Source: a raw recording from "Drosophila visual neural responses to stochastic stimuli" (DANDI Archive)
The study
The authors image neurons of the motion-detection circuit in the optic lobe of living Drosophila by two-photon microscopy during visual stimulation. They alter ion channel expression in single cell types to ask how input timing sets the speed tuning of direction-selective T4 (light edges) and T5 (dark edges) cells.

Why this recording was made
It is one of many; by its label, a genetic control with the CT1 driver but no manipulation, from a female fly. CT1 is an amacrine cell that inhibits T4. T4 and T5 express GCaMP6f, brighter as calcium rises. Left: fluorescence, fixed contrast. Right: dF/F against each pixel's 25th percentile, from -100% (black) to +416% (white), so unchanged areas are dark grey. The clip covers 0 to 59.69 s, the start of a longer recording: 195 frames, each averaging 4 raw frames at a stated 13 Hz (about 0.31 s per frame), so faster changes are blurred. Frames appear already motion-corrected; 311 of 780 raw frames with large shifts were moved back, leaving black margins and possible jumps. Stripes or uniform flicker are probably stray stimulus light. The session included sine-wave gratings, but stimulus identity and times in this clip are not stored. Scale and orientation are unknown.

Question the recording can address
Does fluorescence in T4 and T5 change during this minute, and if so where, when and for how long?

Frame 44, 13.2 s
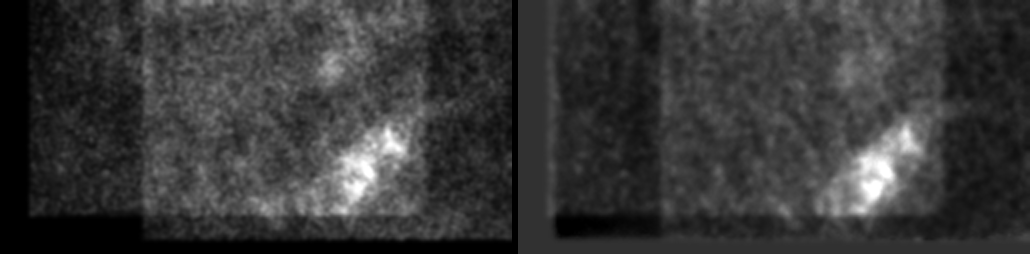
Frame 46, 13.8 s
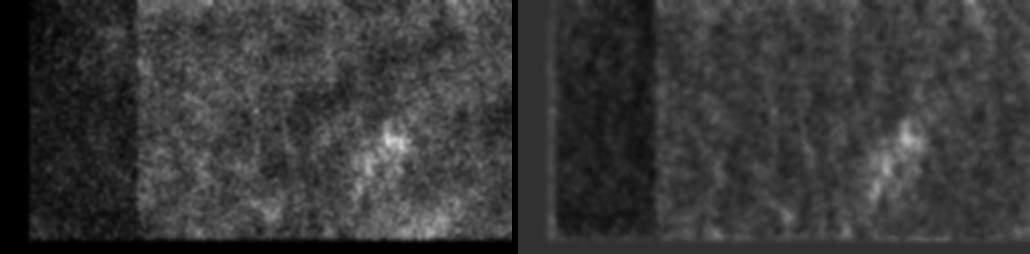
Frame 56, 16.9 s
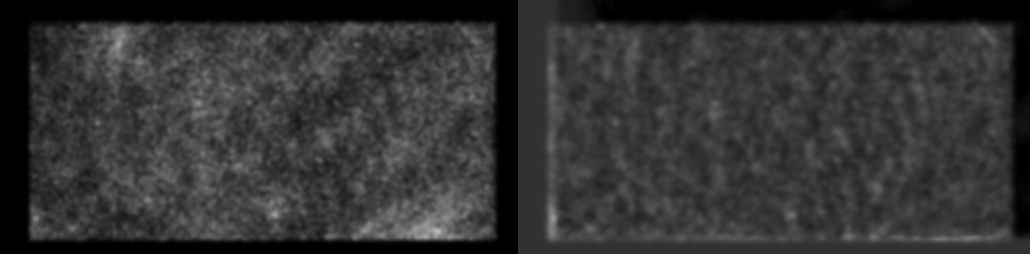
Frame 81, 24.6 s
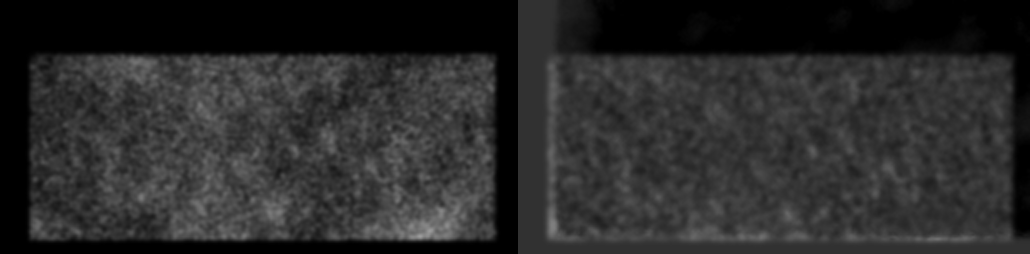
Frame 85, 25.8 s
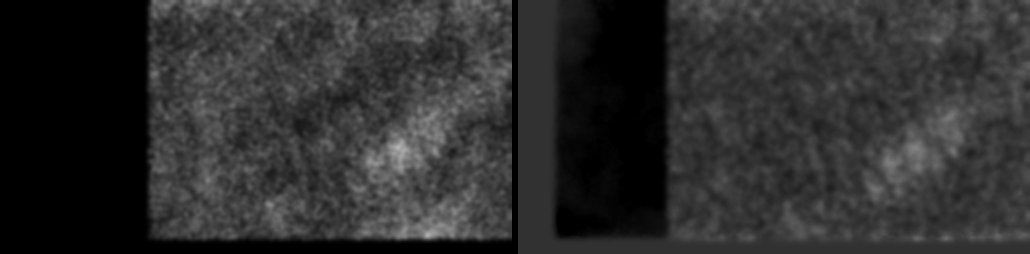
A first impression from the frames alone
Travel in opposite directions seems to use two parallel, offset tracks instead of one row. Seen: the notes treat the activity as one row run in both directions, but the same fixed close-up shows different sites. In bursts 1 and 2 (13.2-13.8 and 25.5-25.8 s) the diagonal cluster lies clearly below the dark strip. In burst 3 (33.8-34.2 s) the bright row lies on or along the strip itself, and the burst 1 site shows at most a faint haze. Burst 4 (45.8 s) also starts at the strip's edge, above the burst 1 and 2 track. By eye the offset is about a fifth of the field height. The lower bright area is in nearly the same place at 13.5 and 34.2 s, so displacement does not easily explain it. The chain at 35.1 s also runs somewhat above the band of 12.0 s, an offset of the same sense. Established: T4 and T5 axons sort into four lobula plate layers by preferred direction. Inference: each track may be a layer, or a set of subtypes, that fires for one direction and stays mostly silent for the other. That would be indirect evidence of direction selectivity, which the notes said could not be judged, and it would revise the 'same processes reversed' reading.

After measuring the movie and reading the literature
Opposite-moving activity waves use two parallel tracks
In one fly's motion-detecting tissue, two waves of activity travelling one way across the picture lit one strip and two waves travelling back lit a neighbouring strip, as expected if cells preferring opposite directions sit in separate layers; one of five other flies showed the full pattern.

T4 and T5 cells respond to motion in one direction, and their axons end in four stacked lobula plate layers according to that direction. The first reader noticed that activity travelling in opposite directions seemed to use two parallel rows rather than one row run backwards.

What could not be tested comes first. Stimulus direction is not stored, later trials are not in the clip and no layer is labelled, so direction selectivity is inferred from travel in the image. There are two bursts per direction; a two-and-two site grouping would match direction by chance one time in three.

In the main movie the observation holds for 4 of 4 bursts. I re-aligned every frame on non-active tissue, removing errors of up to about 4 px that inflated the offset. The tracks remain 17-24 px apart, while bursts travelling the same way differ by 2-4 px. Masks drawn from bursts 2 and 4 predicted bursts 1 and 3: dF/F 1.50 in the lower and 0.43 in the upper mask for burst 1, 0.55 and 1.54 for burst 3. This is a bias, not silence. Travel is rightward twice, then leftward twice.

Frame averaging blends some positions, but unblended frames show the offset. A depth shift is weakened, not excluded. Background texture differs between burst groups more than between quiet frames, which counts against my reading; but it differs most between bursts 3 and 4, which share a track. Frames with similar displacement still use different tracks.

Other flies support it only partly. Travel reversal repeats in 3 of 5; the complete pattern appears in 1 of 5. Site grouping holds for 4 of 4 bursts in other2, 3 of 4 in other4, 2 of 4 in other3 and 0 of 4 in other6; the fifth has no clear bursts. In other4 and other6, burst 2 travels rightward yet resembles leftward burst 4, which a simple two-layer account does not predict.

The best explanation remains neighbouring layers with opposite preferred directions, swept in retinotopic order (about 75%). Edge type or cell compartment, different visual-field height and depth shift are the remaining rivals.

This would be ordinary biology. Adjacent regions for different directions were mapped in T4/T5 terminals (PMC5047565), and layer assignments are stated in PMC5582866. The source abstract does not mention it and the paper could not be opened. The value is corrective: for this clip, 'the same processes reversed' should be dropped as the default reading.

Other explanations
R1 Misregistration, projection or averaging: single plane, so no depth projection. Each frame averages 4 raw frames and some blend two positions (44, 110), which can double or blur a site, but the offset is present in unblended frames (45, 83, 85 v 112, 113). 17-24 px remains after removing errors of up to 4 px. About 2%.
R2 Depth shift or deformation with brain movement: not excluded. Background texture in bursts 1-2 v 3-4 correlates 0.73-0.76, below the quiet 5th percentile of 0.83. However bursts 3 v 4, which share a track, correlate least (0.65), while each group resembles the quiet mean (0.80-0.89; quiet pairs 0.91-0.93), so background change does not predict the track. Frames with similar margins still differ: 41-42 v 115 (y 107-108 v 86 at x = 108), and 83-85 v 151 (86-87 v 56 at x = 180, though 151 also has a top margin). About 8%.
R3 Light v dark edges (T4 v T5) or different compartments (dendrites v terminals) rather than direction: T4 and T5 of one subtype share a lobula plate layer (established), which argues against it in the main movie, but the burst 2 exceptions in other4 and other6 would fit it. About 10%.
R4 Passes at different heights of the visual field: not excluded by the clip. About 5%.

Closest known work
Nearest opened: PMC5047565 (Yue et al. 2016). Calcium imaging of T4/T5 terminals in lobula plate; four adjacent layers respond to the four cardinal grating directions. Same: different directions light separate adjacent regions. Differs: known gratings and averaged maps; here the stimulus is unknown and a travelling front is followed. Nothing conceptually new is left.
PMC5582866 (Haag et al. 2017, opened): layer 1 front-to-back, 2 back-to-front, 3 upward, 4 downward, citing Maisak et al. 2013; lobula plate retinotopic. Differs in local stimuli. Maisak et al. itself was not opened.
PMC10522332 (opened): cites the four-direction scheme; sorts ROIs into T4 or T5 by light v dark edges; no layer map in the passages read.
PMC13211874 (opened): C2/C3 feedback inhibition; the passages read show no layer map.
PMC6361130, PMC7240302, PMC5997761 (abstracts only): four subtypes; the first and third state projection to four layers.

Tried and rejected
Registration locking onto bright activity: rejected, landmarks align to a few px. Depth shift: weakened, not excluded. Burst 5 (58 s) as a repeat of burst 1: begins at a similar border group, but whole-map correlation is -0.04 in the main movie, so not supported; its window is cut off by the end of the clip. Held-out mask test in other flies (masks from bursts 1 and 4): burst 3 preferred the upper mask in 4 of 4; burst 2 preferred the lower clearly in only 1 of 4 (other2 1.54 v 0.46), weakly in other3 (0.81 v 0.64), not in other4 (0.90 v 1.03) or other6 (0.65 v 0.67). Travel in other3: rho -0.13, +0.26, -0.37, -0.08, no clear reversal. Whole-field correlations and ridge offsets in other flies were noisy (SD up to 26 px).

